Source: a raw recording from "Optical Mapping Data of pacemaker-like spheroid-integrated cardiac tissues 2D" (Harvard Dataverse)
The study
The collection holds optical mapping of engineered neonatal rat ventricular cardiomyocyte tissues (sink) joined to pacemaker-like spheroids (source). A companion 2D set compares source/sink pairings; for this 3D sample, genetic modification, treatment and the meaning of "20u" are unrecorded.

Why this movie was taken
To map calcium over the whole 3D tissue, a rectangular frame with three openings and a neck and tab at right (the spheroid site is inferred to be there, not labelled). Left: raw fluorescence, gamma 0.8. Right: dF/F of the same field, black 0 to white 0.22; brighter means higher calcium. The indicator and pixel size are unknown. The 400 frames, 10 ms apart, each average 2 camera frames (200 Hz) and cover 15 to 19 s of a 30 s recording. No stimulus is recorded; the tissue is inferred to be unpaced. dF/F uses Gaussian smoothing and a running 3 s 10th-percentile baseline, without camera offset subtraction. Without motion correction, movement can alter dF/F at edges; glow outside the tissue is probably scattered light. The excerpt was not chosen for its content and may be uneventful.

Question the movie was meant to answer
Does calcium change in the tissue without recorded pacing, and if so where, when and in what spatial pattern?

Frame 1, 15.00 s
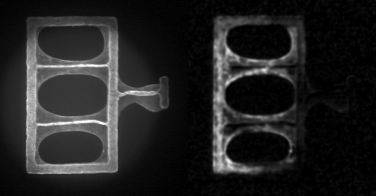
This engineered tissue is a sheet of neonatal rat ventricular cardiomyocytes shaped into a frame: two long rails joined by end strips and two crossbars around three openings, with a neck and tab where the pacemaker-like spheroid probably sits. In such myocytes generally, an action potential opens L-type calcium channels, the entering calcium triggers release from the sarcoplasmic reticulum, and SERCA and the sodium-calcium exchanger then clear it. Gap junctions pass the excitation from cell to cell, so a small source can drive a large sink only if it supplies enough current. Without recorded pacing, any beat here must arise within the tissue, and the recording can show where calcium rises first and how it spreads.

The tissue is already partway through a calcium transient. Calcium is well above baseline in the rail far from the neck and in the myocytes bordering the openings, but close to baseline in the rail beside the neck and in the neck and tab. A single frame cannot say whether the near rail has yet to be activated or has already recovered. The brightly stained ridges along the crossbars show little relative change, perhaps because dense or weakly responsive material adds steady fluorescence there.

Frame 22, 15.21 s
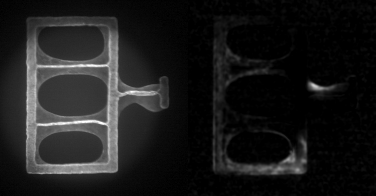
Most of the frame is now in the recovery phase of its calcium transient. Calcium falls smoothly over about 0.2 s in the far rail and around the openings, as expected when SERCA and the sodium-calcium exchanger clear it. The middle of the near rail loses its faint residual signal without rising first, which favours the earlier note's second option: it had already recovered, so that beat probably reached the neck side before the far rail.

That beat is still travelling elsewhere. Its front runs along the lower end strip from about the middle at 15.00 s, reaches the near rail's end by about 15.07 s, and then climbs most of the way to the lower crossbar. The corner beside the lower opening is slightly ahead of it, half risen by 15.02 s, and the strip between already holds faint calcium, so a weaker early response probably preceded the main front; its cause is unclear. From about 15.14 s the upper flank of the neck brightens, first at the waist and by about 15.19 s where it meets the rail. This may be a new beat starting near the inferred spheroid, but the adjoining rail has not followed. The tissue hardly shifts, so motion is unlikely to explain either rise.

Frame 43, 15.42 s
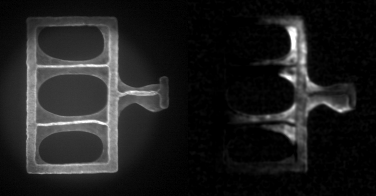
The myocytes are starting a new beat, and it now spreads from the neck into the frame. Calcium rises first on the neck's upper flank at its waist, runs both ways along the flank, then fills the lower half and tab, and by 15.28 s the adjoining near rail. The rail lags the waist by about 0.11 s. About 0.04 s of that is spread along the flank to the rail junction; the remaining 0.07 s may arise because the narrow neck must charge a much larger sink. This ordered spread makes motion alone an unlikely explanation. It points to a source in the neck, though not specifically in the tab, which brightens about 0.1 s after the waist.

A second front continues up the near rail from the lower corner and meets the neck's front near the lower crossbar by about 15.32 s. It is the continuation of the wave seen in the lower end strip, so the previous beat probably re-enters recovered tissue.

Calcium then rises toward the upper corner and along the crossbar borders. The far rail has returned to baseline and is not yet activated, while the neck's upper flank is already declining.

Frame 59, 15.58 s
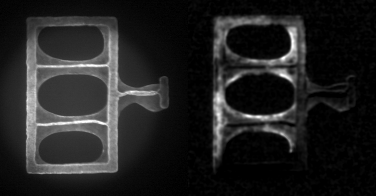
The beat crosses the frame and activates the far rail while the neck and near rail recover. Calcium reaches the far end of the lower crossbar by about 15.45 s, but the adjoining rail rises clearly only from 15.50 s, perhaps because a thin bridge must depolarise a wider sink. A second front arrives through the upper end strip at about 15.53 s. The two meet near the upper crossbar by 15.58 s, where they should extinguish each other because the myocytes behind each front are refractory.

The lower front also moves down the far rail to its lower corner. The lower end strip loses its faint remaining calcium without joining this spread, so it was probably activated earlier and is now recovering. If this front turns into that strip and re-emerges at the near rail's lower corner, the re-entry idea gains support. The calcium transient around the near side of the upper opening persists longest.

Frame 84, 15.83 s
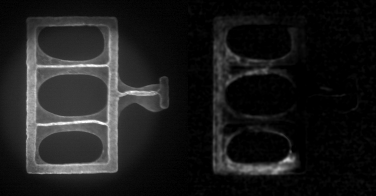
The beat does turn into the lower end strip, strengthening the re-entry idea. After the far rail's lower corner activates at about 15.60 s, calcium rises progressively along the strip and reaches the near rail's lower corner by about 15.79 s. That corner is now the strongest signal in the tissue, about 0.79 s after its previous late rise. This time the strip next to the corner fills first, whereas last time the corner was slightly ahead of it. This fits a wave circling the lower opening: up the near rail, across the lower crossbar, down the far rail and back through the end strip.

Meanwhile the near rail and neck have returned close to baseline, and the far rail and opening borders are declining as their myocytes clear calcium. The tissue ahead of the front has therefore probably regained excitability, although calcium does not measure refractoriness directly. A faint patch at the waist of the neck's upper flank lies where the last beat began and may be the next one starting, but it is still too weak to be sure. Re-entry would gain further support if the corner front climbed the near rail before the neck fired; if it died there, this would be a single late-arriving beat.

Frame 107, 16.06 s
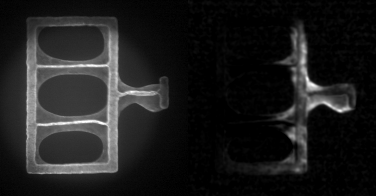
The neck fires again while the previous beat's wave is still leaving the lower corner. Calcium rises at the waist of the upper flank by 15.84 s, about 0.69 s after its last onset, then at the rail junction by 15.88 s, in the lower half by 15.94 s and in the tab by 15.98 s. Because the adjoining rail is still at baseline and the flank facing away from the corner leads, the neck probably has its own pacemaker site, out along that flank rather than at the rail junction, although calcium could miss weak electrical conduction.

The corner front does not die: it climbs the near rail from about 15.92 s, while the neck excites the rail's middle by 15.98 s. The two merge near the lower crossbar by about 16.03 s, where they probably extinguish each other. The wave therefore re-enters recovered myocytes, but it does not seem to time the neck: the corner led the neck by about 0.16 s last time and only 0.06 s now. The simpler reading is that the neck paces and each beat's slow tail meets its successor.

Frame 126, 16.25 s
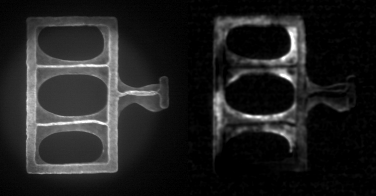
The new beat repeats its predecessor's route through the frame, supporting the reading that the neck paces the tissue and its geometry sets the path. Calcium spreads along the lower crossbar to its far end by about 16.12–16.16 s, but the adjoining far rail rises only from about 16.19 s. This second pause of similar length makes a source–sink mismatch at the junction more plausible, though poor coupling there would look the same.

A second front crosses the upper end strip in about 0.13 s and enters the far rail by 16.22 s. By 16.25 s the two fronts are separated mainly by the still-quiet rail beside the upper crossbar, so that crossbar's own slower wave arrives too late to lead.

The neck and outer near rail are recovering, whereas myocytes beside the upper opening still hold high calcium, mainly because they fired later and rise higher; their transient is only slightly longer. The lower end strip has returned to baseline as the lower front descends towards it, so another late passage is possible.

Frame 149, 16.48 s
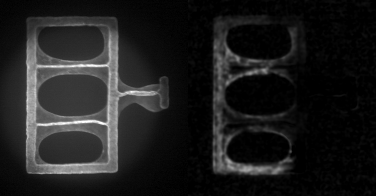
The beat finishes activating the far rail, and its lower front takes the late return path through the end strip a second time. The two fronts close the quiet gap beside the upper crossbar by 16.29 s, and no wave emerges beyond it, consistent with mutual extinction between refractory myocytes. The lower corner of the far rail activates at about 16.29–16.33 s. Calcium then advances along the strip, nearing the near rail by 16.48 s, about 0.7 s after the previous arrival. This repeat shows that the late passage belongs to the tissue's regular activation route.

Behind the fronts, the neck and near rail return to baseline and the far rail declines as its myocytes clear calcium. The middle of the upper crossbar's lower border is the last part of that crossbar to brighten, passing half its rise at about 16.28 s, and so is also late to recover.

The returning front again faces probably recovered myocytes. If the neck keeps its roughly 0.69 s interval, it should fire near 16.53 s; firing before the returning wave climbs the near rail would further support neck pacing.

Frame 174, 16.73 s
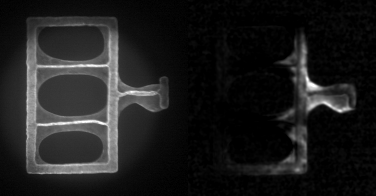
The neck fires again before the returning wave can reach it, as neck pacing predicts. Calcium appears at the waist of its upper flank by 16.53 s, about 0.69 s after the last onset, while the rail between neck and lower corner is still at baseline. The rail junction of the flank follows by about 16.58 s, the lower half by 16.65 s, and the tab is clearly active by 16.69 s. This third repeat of flank before tab, each starting at the waist, makes a stable pacemaker site out along the flank more likely than one in the tab.

The previous beat's tail reaches the inner part of the lower corner at about 16.50 s, but climbs the rail only by about 16.61–16.65 s. Such a pause may mean the turn into the rail is another source–sink mismatch, or that coupling is weak there. By 16.73 s the two fronts are meeting near the lower crossbar, and calcium is entering both crossbars. The far rail has meanwhile recovered. Two neck intervals have been the same, although the corner's rise led the neck by about 0.16 s once and 0.06 s twice; this fits a tail timed by the preceding neck beat, not one that triggers the next, though a weak influence cannot be excluded.

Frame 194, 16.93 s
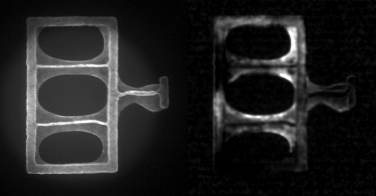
The third beat repeats the established route, with the neck and outer near rail recovering as the frame activates. Calcium reaches the far end of the lower crossbar by about 16.83 s, but the adjoining far rail rises only by about 16.90 s, a third similar pause that favours a fixed property of that junction: source–sink mismatch or weak coupling. The upper end strip's front enters the far rail by 16.93 s.

The upper crossbar is more revealing. Its upper border conducts steadily from about 16.80 s, while calcium on its lower border stays confined to the near corner until about 16.86 s, then appears along most of its length by 16.90 s. Its far part brightens before its middle and together with the neighbouring stretch of the upper border. Myocytes there were probably excited across the dense central ridge rather than only from the near corner, although faint earlier activity could be missed. The crossbar activates at the same point in the beat as last time, and the rail beyond it again remains quiet. The lower end strip has returned to baseline ahead of another possible tail.

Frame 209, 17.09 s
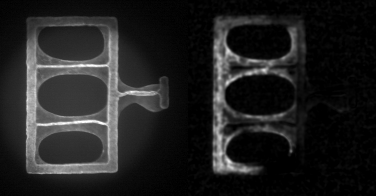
The beat completes its passage through the far rail and sends its tail into the lower end strip for a third time. The two fronts close the quiet gap beside the upper crossbar by 16.96–16.98 s, and again no wave emerges. The lower corner activates by about 16.98–17.01 s, roughly 0.7 s after last time, and calcium then reaches about the strip's midpoint by 17.09 s. The neck and outer near rail return close to baseline, so the tail again approaches probably excitable myocytes. If the rhythm holds, it should reach the lower corner near 17.2 s, with the neck firing at about 17.22 s.

In the upper crossbar, the middle of the lower border peaks after both ends, and a small calcium signal crosses the dense ridge there, half risen by about 16.95 s. At this spot calcium rises on the upper border first, then on the ridge about 0.05 s later, then on the lower border. Responsive myocytes therefore probably span the ridge, and excitation may cross it here, although overlapping signals could also give the ridge an intermediate time. The rest of the lower border is already active, so this bridge is not where excitation first reached it.

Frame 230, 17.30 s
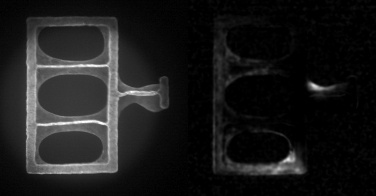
The neck starts a fourth beat almost on the predicted schedule, again while the near rail between it and the lower corner is quiet. Calcium appears faintly on the upper flank by 17.22 s, about 0.69 s after the last onset. As in the earlier beats, the first signal lies near the neck's narrow waist, then strengthens toward the rail junction by 17.30 s. The pacemaker site therefore probably lies out along the flank. Movement at this edge could bias so weak an onset, but the tissue shifts very little.

The previous beat's tail reaches the lower corner by about 17.19–17.23 s, again slightly ahead of the neck. Calcium rises first beside the opening and fills the outer corner by 17.27–17.30 s, as expected if the wave takes the short inner path around the turn. It has barely entered the rail above, a second similar delay that favours source–sink mismatch or weak coupling there. Elsewhere the myocytes are clearing calcium, with the far rail approaching baseline.

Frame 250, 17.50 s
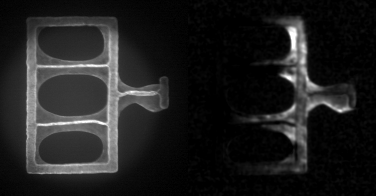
The neck's fourth beat captures the frame while its predecessor's tail is still climbing the near rail. Calcium strengthens at the upper flank's rail junction by 17.33 s, then fills the neck's lower half and tab and enters the adjoining rail by 17.37 s. The rail again lags the waist by about 0.11 s, so this delay is reproducible and the tab still does not lead. The tail and neck fronts join near the lower crossbar by about 17.43–17.47 s, where they probably extinguish each other.

Calcium reaches the upper corner by 17.47 s and nears the far end of the lower crossbar by 17.50 s. In the upper crossbar, the upper border conducts toward the middle while the lower border stays confined to its near corner, as in the last beat. Myocytes beside the upper opening also rise slightly after the rail's outer band, suggesting that the dense ridge between them delays sideways spread. The far rail has recovered and awaits activation.

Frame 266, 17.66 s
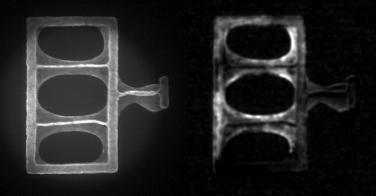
The fourth beat crosses the frame on schedule and activates the far rail, about 0.7 s after the previous passage. Calcium reaches the far end of the lower crossbar by 17.53 s, but the adjoining rail brightens faintly only at 17.58 s and clearly by 17.61 s. This is a fourth similar pause at that junction.

In the upper crossbar, the lower border again stays confined to its near corner until 17.55 s, then shows calcium along much of its length by 17.58 s, behind the upper border. Such near-simultaneous onset favours excitation across the dense ridge. Both borders are active near the far end by 17.63 s, yet the rail beyond is still quiet. The end-strip and lower fronts nearly close that gap by 17.66 s, so this crossbar may be pre-empted during a similar junction delay rather than blocked.

The neck and outer near rail are recovering. The lower end strip is near baseline as the descending front approaches the far rail's lower corner, so another tail is likely.

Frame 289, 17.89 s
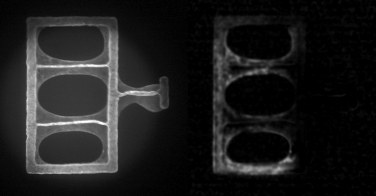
The fourth beat finishes activating the far rail and sends its tail through the lower end strip again. The fronts close the quiet gap beside the upper crossbar by 17.70 s, and no wave emerges beyond it. The far rail's lower corner activates at about the same time; calcium then advances steadily along the strip and reaches the near rail's corner by 17.89 s, about 0.7 s after the last arrival. The corner again rises first beside the opening, supporting the short inner path around the turn.

Just above that corner, the opening's border keeps its calcium until about 17.85 s and ends abruptly at a small spot, while the myocytes below are already at baseline. This sharp step in recovery reflects separate activation: calcium came down the border from the crossbar side, reaching the spot only at about 17.60 s, whereas the myocytes below last fired with the preceding tail. Excitation from above therefore probably stops at this spot, though a local edge artefact could sharpen the step.

The neck is back at baseline apart from a thin ridge trace, probably movement. Its next beat is due near 17.92 s.

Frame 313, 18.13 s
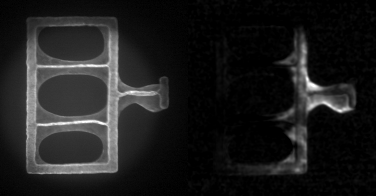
The neck starts its fifth beat close to schedule, again before the previous beat's tail can reach it. Calcium appears on the upper flank near the waist by 17.92 s, about 0.69 s after the last onset, then strengthens toward the rail junction by 18.01 s. This is another waist-first onset, so a pacemaker site out along the flank remains the best reading, though calcium cannot identify the cells. The lower half, tab and adjoining rail follow by about 18.05 s.

The tail fills the lower corner by 17.97 s but enters the rail above clearly only at about 18.0–18.05 s, climbing its outer band while the opening's border stays quiet. By 18.13 s it joins the neck's front near the lower crossbar. Excitation therefore probably detours around poorly conducting or weakly responsive tissue at the inner edge, which could explain the repeated pause.

The border above the spot fades last, with a faint trace to about 18.05 s, as expected for myocytes that the previous beat reached late.

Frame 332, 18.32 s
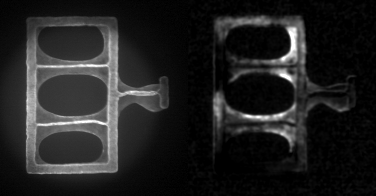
The fifth beat takes the same route through the frame, so its path is probably set by fixed tissue structure. Calcium reaches the far end of the lower crossbar by 18.23 s, but the adjoining rail brightens faintly only at about 18.29 s and clearly by 18.32 s, a fifth similar pause. The upper end-strip front enters the far rail by 18.32 s, leaving a quiet gap beside the upper crossbar.

In that crossbar, the lower border's calcium stops sharply near its near corner until 18.23 s, then appears faintly along most of its length by 18.26 s, trailing the upper border. The repeat again favours excitation across the dense ridge.

Beside the lower opening, calcium extends down the inner border from the crossbar and stops at the spot noted earlier, while the myocytes below recover. The sharp recovery step there probably marks where this later, downward activation ends against poorly conducting tissue. The neck is recovering; its thin outlines are probably movement.

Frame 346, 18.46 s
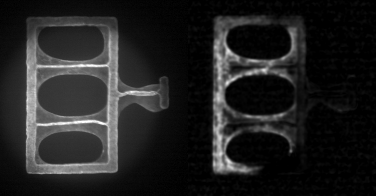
The fifth beat finishes activating the far rail and sends its tail into the lower end strip for another circuit. The two fronts close the gap beside the upper crossbar between 18.34 and 18.37 s, about 0.7 s after the last closure, and no wave emerges beyond it, again consistent with mutual extinction. The far rail's lower corner activates by about 18.37–18.39 s, and calcium reaches roughly the end strip's midpoint by 18.46 s.

Along the lower far rail, calcium rises first in the outer band, while the lower opening's border fills clearly only by 18.39–18.41 s. Sideways spread there is probably slowed by weak coupling, much as suggested beside the upper opening.

In the upper crossbar, the bridge across the dense ridge is half risen by about 18.33 s, again after the upper border beside it and just before the middle of the lower border. Excitation may therefore cross there each beat, but the rest of the lower border is already active, so this is not its first entry. The neck and near rail approach baseline; if the rhythm holds, the neck should fire near 18.6 s, shortly after the tail reaches the lower corner.

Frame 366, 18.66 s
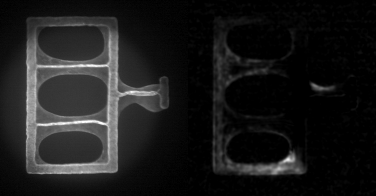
The neck starts its sixth beat on schedule, again just after the previous beat's tail reaches the lower corner. Calcium appears on the upper flank near the waist by 18.62 s, about 0.69 s after the last onset, and extends to the rail junction by 18.66 s. All six beats have now begun at the waist, which strengthens the case for a pacemaker site out along the flank. The adjoining rail stays quiet, so the tail shows no visible path to the neck.

The tail reaches the corner by 18.56–18.59 s, rising first beside the opening and spreading to the outer corner by 18.66 s. It lights the myocytes right up to the spot where the border's older calcium signal ends, so most of the tissue below that step can respond. The earlier downward activation may have stopped partly because these cells were still refractory from the preceding tail, not only because conduction is poor there, as I suggested earlier. The far rail and crossbars continue clearing calcium.

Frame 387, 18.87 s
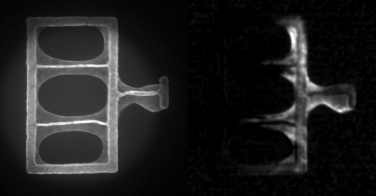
The neck's sixth beat captures the frame while the previous tail is still climbing the near rail. Calcium strengthens at the upper flank's rail junction by 18.69 s, fills much of the neck's lower half by 18.73 s, and reaches the tab and adjoining rail clearly by 18.77 s; at matched stages of the rise, the rail again lags the waist by about 0.11 s. The lower half lights before the rail or most of the tab, so excitation probably crosses the neck's dense ridge directly rather than circling through either.

The tail enters the rail above the corner by 18.73 s, and the two fronts join near the lower crossbar by about 18.80–18.83 s, where they probably extinguish each other. Beside the upper opening, the outer band rises before the inner border, which is bright by 18.87 s, again consistent with slow sideways spread across the ridge.

Calcium now enters both crossbars, leading on their upper borders. The far rail has recovered and awaits the front.

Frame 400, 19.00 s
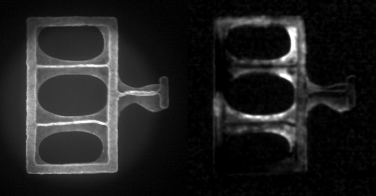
The sixth beat follows the established route and is crossing into the far rail as the excerpt ends. Calcium reaches the far end of the lower crossbar by about 18.91 s, but the adjoining rail brightens only faintly at 18.96 s and clearly by 18.98–19.00 s, a sixth similar pause. The upper end-strip front turns into the far rail by 19.00 s, leaving the rail beside the upper crossbar quiet between the two.

In that crossbar, the lower border stays confined to its near corner through 18.93 s, then shows calcium along most of its length by 18.96 s, behind the upper border. This again favours excitation across the dense ridge.

Calcium thus rises without recorded pacing in six neck-led beats about 0.7 s apart, roughly 86 per minute. The neck is probably the pacemaker, and fixed tissue structure probably sets the route. Calcium alone cannot identify the pacemaker cells, and this beat's collision and tail fall outside the excerpt.

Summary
This frame of neonatal rat ventricular myocytes beats without recorded pacing. The neck leads each beat, with calcium rising at the waist of its upper flank at about 15.14, 15.84, 16.53, 17.22, 17.92 and 18.61 s, or every 0.69 s (about 87 per minute, intervals varying by less than 0.01 s). Calcium reaches the flank's rail junction about 0.04 s later, and the lower half, tab and adjoining near rail by about 0.11 s. Excitation then takes nearly the same route each time: along the near rail, across the lower crossbar and round the upper end strip. The two fronts meet in the far rail beside the upper crossbar and probably extinguish each other.

The lower front continues through the lower end strip and reaches the near rail's lower corner about 0.63 s after the neck onset. By then the near rail has recovered, so the tail climbs it and meets the next neck-led front near the lower crossbar. Behind each front, myocytes clear calcium before the next beat. The repeated route points to fixed tissue structure.

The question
The movie clearly answers whether, when and in what pattern calcium changes. Six neck-led beats recur about 0.69 s apart and sweep nearly the whole tissue. The frames at 15.00 and 17.09 s show late far-rail activity, those at 16.06 and 18.13 s show the neck-led front with the previous tail in the lower end strip, and 19.00 s shows the fronts flanking the quiet gap in the far rail.

It only partly answers where beats start. The flank's waist leads the visible calcium in all six beats, and the tissue barely moves, but calcium does not identify pacemaker cells. The tail reaches the lower corner before each neck beat, yet it does not seem to time it: the corner led by about 0.16 s in the first beat and 0.06 s in the others, while neck intervals stayed the same. In the three later recordings of this tissue, beating every 0.65–0.69 s, the corner still follows the neck by 0.62–0.63 s, while its lead over the next neck beat varies. Hidden conduction to the neck is therefore unlikely but not excluded.

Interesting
1. *The tail outlasts the near rail's refractory period.* It re-enters recovered myocytes every cycle, so a missed neck beat might let it circle the lower opening as sustained re-entry. I am confident of the re-entry into recovered tissue, but the arrhythmia risk is a guess. Optically silencing or cutting the neck mid-cycle would test it, as would cutting the end strip.

2. *The wave pauses where the lower crossbar meets the far rail.* All six beats show this, so a fixed source–sink mismatch or weak coupling is likely, but calcium cannot separate them. Voltage mapping, pacing from the far rail to compare directions, connexin-43 staining and altered junction widths could.

3. *The flank's waist fires before the tab.* The pacemaker cells may lie outside the tab, or the tab may respond weakly or late. Waist before tab, by about 0.1 s in every beat, is fairly secure; which cells fire is not. Voltage mapping with contraction blocked, plus a spheroid-specific label, would test this.

